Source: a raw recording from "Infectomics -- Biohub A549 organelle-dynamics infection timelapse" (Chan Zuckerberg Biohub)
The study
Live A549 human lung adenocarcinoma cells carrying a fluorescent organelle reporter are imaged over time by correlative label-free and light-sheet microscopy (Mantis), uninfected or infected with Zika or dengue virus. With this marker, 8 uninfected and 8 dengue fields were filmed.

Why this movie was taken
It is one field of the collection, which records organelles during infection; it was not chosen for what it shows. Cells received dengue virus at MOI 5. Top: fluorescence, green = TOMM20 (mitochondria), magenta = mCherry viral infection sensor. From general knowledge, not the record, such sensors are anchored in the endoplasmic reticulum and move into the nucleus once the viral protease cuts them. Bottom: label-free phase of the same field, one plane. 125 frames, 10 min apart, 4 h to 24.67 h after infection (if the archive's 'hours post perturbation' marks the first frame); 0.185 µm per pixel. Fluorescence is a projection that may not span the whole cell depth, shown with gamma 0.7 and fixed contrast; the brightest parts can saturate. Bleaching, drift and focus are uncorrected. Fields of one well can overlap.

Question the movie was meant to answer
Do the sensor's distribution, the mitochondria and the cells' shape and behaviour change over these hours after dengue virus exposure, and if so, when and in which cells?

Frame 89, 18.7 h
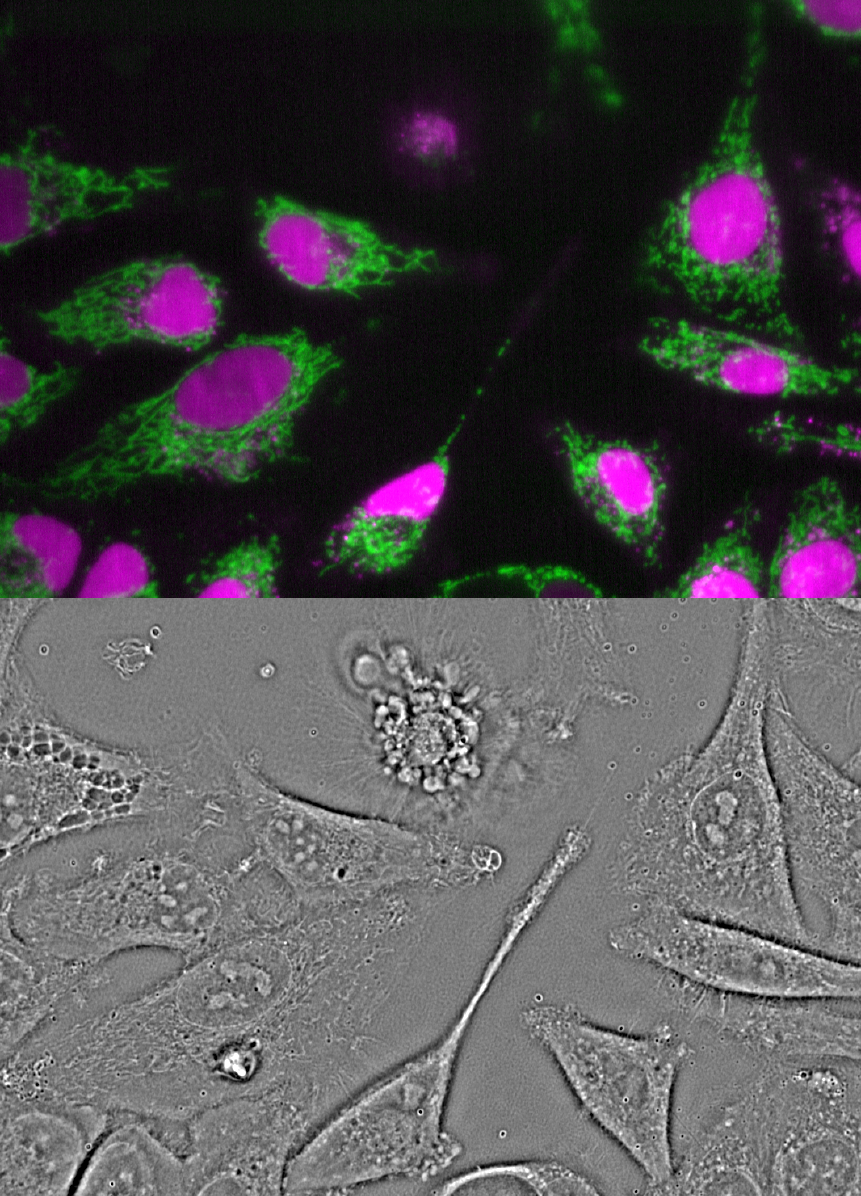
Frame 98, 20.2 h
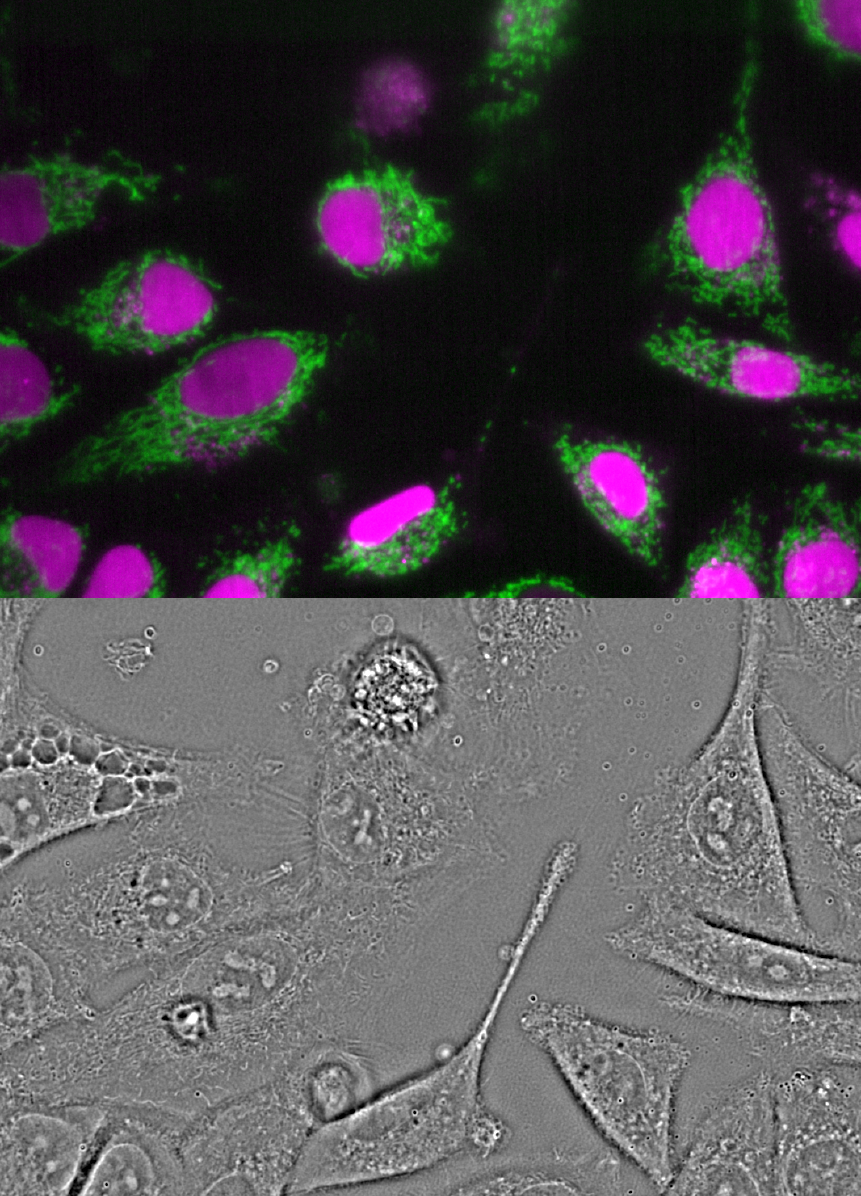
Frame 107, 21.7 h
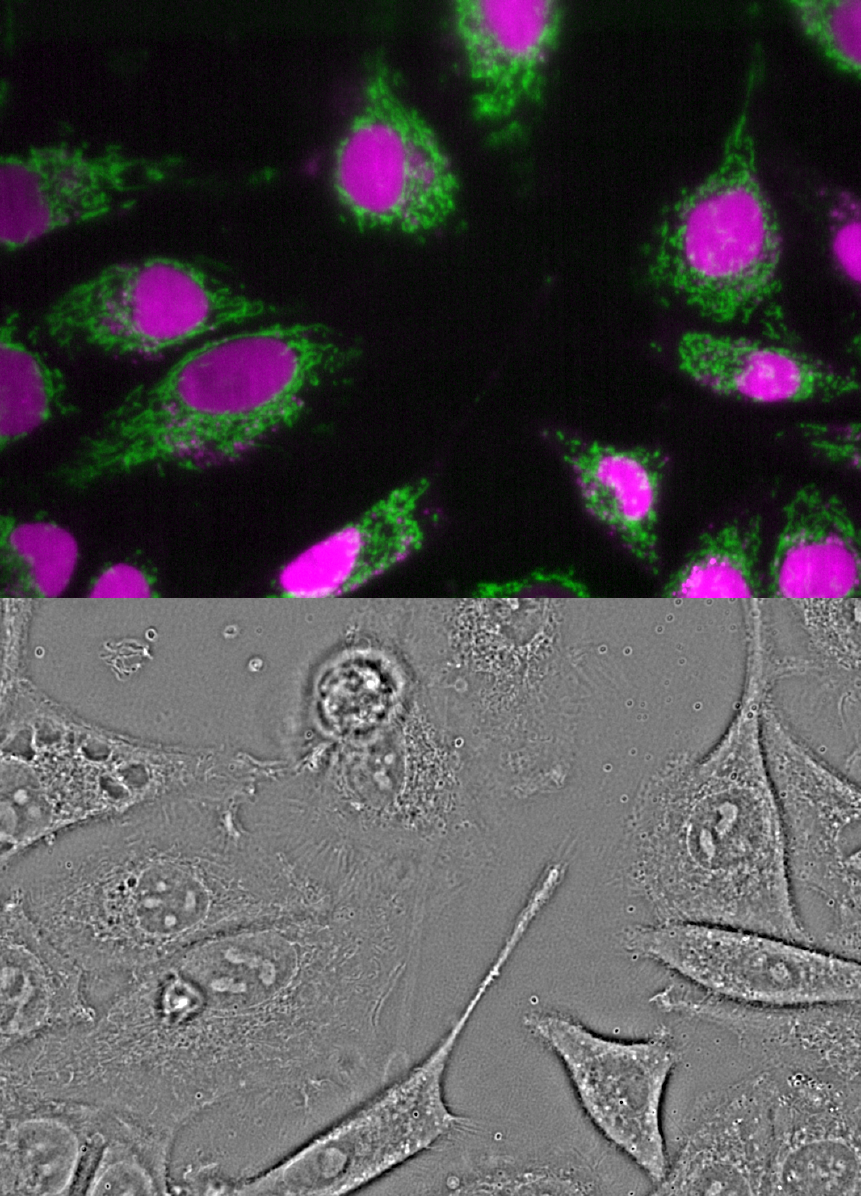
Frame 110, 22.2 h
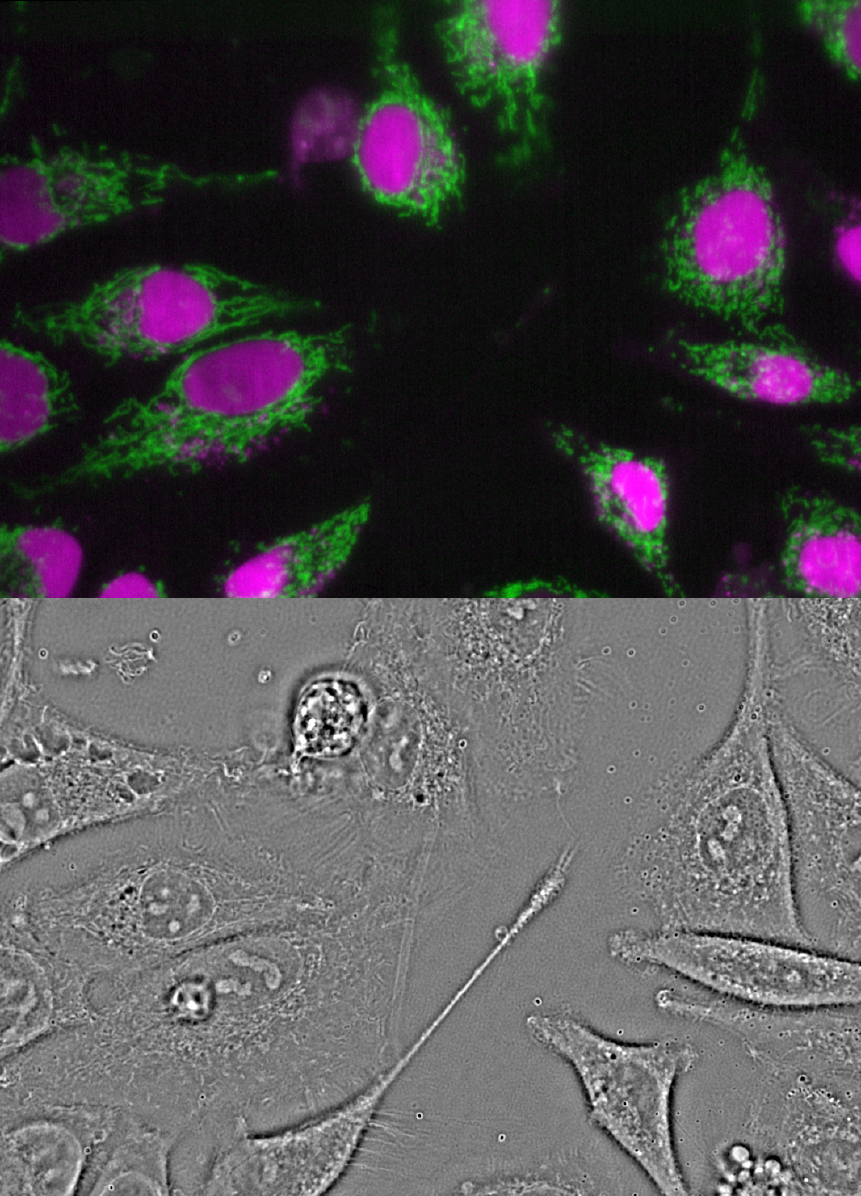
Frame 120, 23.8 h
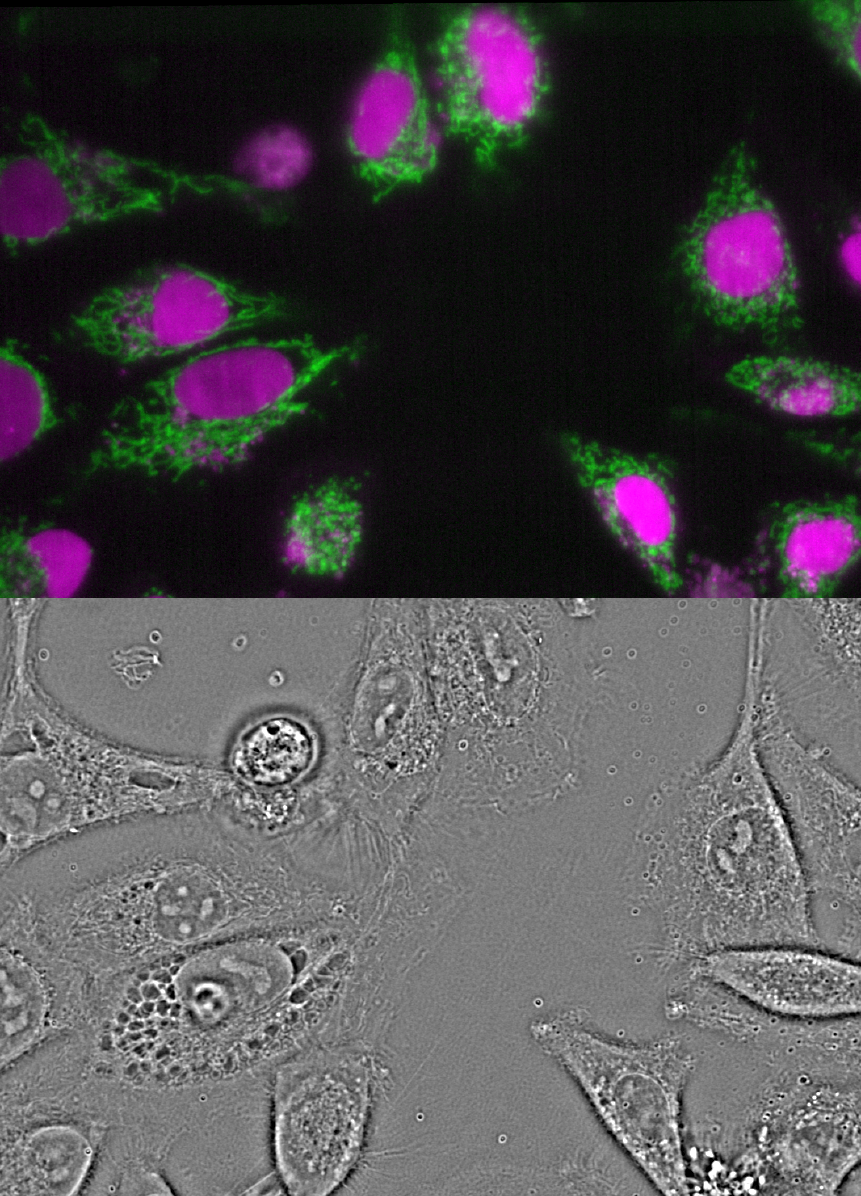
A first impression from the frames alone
Vacuolation appears one cell at a time, within about an hour, and can reverse. Three cells separately develop a honeycomb of sharply outlined vacuoles. In the first, vacuoles are small at 18.2 h, a honeycomb at 18.7 h, fewer and larger by 20 h, and mostly collapsed by 21.7 h while the cell stays spread and keeps its sensor. The first episode begins before the uppermost cell dies, so corpse uptake cannot start it. Reversibility and apparent fusion fit endolysosomes or macropinosomes (osmotic or PIKfyve-type swelling) better than terminal ER paraptosis, though ER remains possible. A pulse-like, cell-autonomous vacuolation cycle in sensor-positive cells is not explained by the background.

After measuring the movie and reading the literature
Dengue-exposed cells foam up; some partly recover
In three filmed fields of one dengue-exposed well, six lung cells suddenly filled with clear bubbles; in one the bubbles went out of view within about two hours and in two others they partly shrank, while the cells stayed in place.

Some dengue-exposed A549 cells abruptly fill with clear, sharply bounded vacuoles while neighbours stay normal. What causes this, and which compartment swells, is untested here: there are no ER, LAMP1 or dextran markers, no inhibitor and no phase volume.

Appearance is real. The left-edge cell is granular at 17.8 h, has separate vacuoles at 18.2 h and a honeycomb by 18.7 h. Its vacuole area rises from 5-17 to about 82 um2, then falls to about 30, while number drops and the largest vacuole grows, as expected if they merge. Recovery is partial: area rebounds to 53 and ends at 33. The lower central cell starts at 22.5 h and is still growing at the end. The third shows a few large vacuoles in the last half hour. So in this movie reversal is 1 of 3, and partial.

Two other fields of the well add three cells. One in field_C_2_001000 gains vacuoles at about 20.3 h and shows none by 22.5 h, with neighbouring phase detail equally sharp; but this is one plane, and its mitochondrial channel does not confirm it. One in field_C_2_000001 partly shrinks, with a noisy area trace. One leaves the frame. Overall, of six cells one cleared, two shrank partly, two were still vacuolated at the end and one was lost. None was seen to repeat, so "cycle" is unsupported.

Two uninfected fields show no honeycomb cell, though isolated vacuoles occur there. About 6 of 48 against 0 of 24 nuclei gives p about 0.08: suggestive, from one well. "Sensor-positive" was measured clearly in four of six.

Mitochondria are displaced but filamentous, so they are not what swells. Shrinkage and merging suit endosomes or macropinosomes, as in drug-induced and polyomavirus vacuoles. Compact mCherry puncta argue against one lysosomal pool; clear spaces against the nucleus and the Zika precedent keep ER nearly as likely. Corpse uptake is argued against cleanly only in the first cell.

No paper accompanies the dataset. Virus-induced transient vacuolation and flavivirus vacuolation are both known; hours-long vacuolation with shrinkage in dengue-exposed epithelial cells was not found, but the key Zika paper could not be opened. I score it a new case of a known kind. Blinded per-cell scoring of all 16 fields in the phase volumes, with markers, would decide.

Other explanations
Focus change or vacuoles leaving the plane. Appearance: 0.05 (reference sharpness stable). Disappearance: 0.25. The C_2_001000 cell, the only complete loss, has no TOMM20 test, its contrast changes as a whole before and after, and its fluorescence shows no clear voids; its TOMM20 reference sharpness fluctuates 4.9-7.8.

ER dilation / early paraptosis: 0.40 as compartment. For: ZIKV precedent, perinuclear clear crescents. Against a terminal programme: 3 of 6 cells shrank or lost vacuoles, and none of the 5 followed in frame was seen to die while vacuolated; but follow-up is at most about 6 h, so later death is untested.

Swollen mitochondria: 0.03. TOMM20 does not ring the vacuoles.

Corpse or debris uptake as sole cause: 0.15. Cleanly argued against in only 1 of 6 cells: cell 1 starts at frame 86 (18.2 h), when the stills show the uppermost cell intact. The C_2_000001 cell starts at about frame 100-102, before the large cell bursts (104-108), but other corpses were already present there and in C_2_001000, and debris lies over cell 2 before onset.

Spontaneous or imaging-stress vacuolation: 0.3. For: p about 0.08, one well, few controls, isolated vacuoles in an uninfected cell. Against: no honeycomb in two uninfected fields.

Lipid droplets: 0.02. Low-phase polygonal lumens with bright septa do not fit.

Sensor level as driver: the three main cells are dim (0.15-0.27), but the C_2_000001 cell is bright (0.55), so no consistent relation.

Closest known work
Nearest opened: PMC11581322: BK polyomavirus causes transient vacuolation of a fraction of kidney cells, filmed live; vacuoles dextran/Rab7/Lamp1-positive, ER- and mitochondria-negative. Same: virus, subset of cells, transient. Differs: unrelated DNA virus, entry-driven (late wave around lysed cells), lasting about a day. Left as new: vacuolation with shrinkage within hours, filmed in dengue-exposed epithelial cells.

PMC7508361 (opened): ZIKV in myoblasts, vacuolation with ER changes, called paraptosis-like; says ZIKV vacuolates most cell lines, citing Monel et al. 2017. Same: flavivirus vacuolation. Differs: ZIKV, EM, presented as death, no reversal in the passages read.

PMC5470047 Monel et al. 2017 (tried, a check: not in the open collection, NOT read): may be closest; whether it reports dengue or transient vacuoles is unknown.

PMC10803372 (opened): drug-induced Rab7 late-endosome/lysosome vacuoles, reversed within 8 h of washout. Differs: drug, no virus.

PMC9640912 (opened): ER-anchored dengue protease reporter in U2OS cells, translocation from about 8 h with ER expansion; no vacuolation in the passages returned.

Abstracts only: PMC8121593 (dengue exposure vacuolates monocytic phagocytes), PMC9555206 (heparin reduces ZIKV vacuoles), PMC7212415 (lysosomal vacuoles, fish nodavirus), PMC2045667 (dengue triggers the unfolded protein response in A549).

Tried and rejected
Whole-field dark-blob area as a screen: rises in every movie including controls, so not specific. Onset against each cell's sensor rise: the tracker lost cell 2 (landed on background), and cell 1's rise at frames 44-62 may be its entry into the frame; not used. Link to a dim sensor: broken by the C_2_000001 cell. Box measure for the C_2_000001 cell: noisy, 31-49 um2 before onset, 96 at frame 110, 48 at 116, 68 at 119, 39-50 at 122-125, while vacuoles remain visible at 125, so only partial shrinkage by eye. C_2_001000 top-left cell: honeycomb, but it leaves the frame, so reversal is untestable. Another C_2_001000 cell has a dark-dotted ring around the nucleus at frame 125, not followed or counted. Recurrence ("cycle"): 0 of 6 cells seen to repeat. Fate beyond 24.7 h not recorded. Three movies not opened (limit reached).

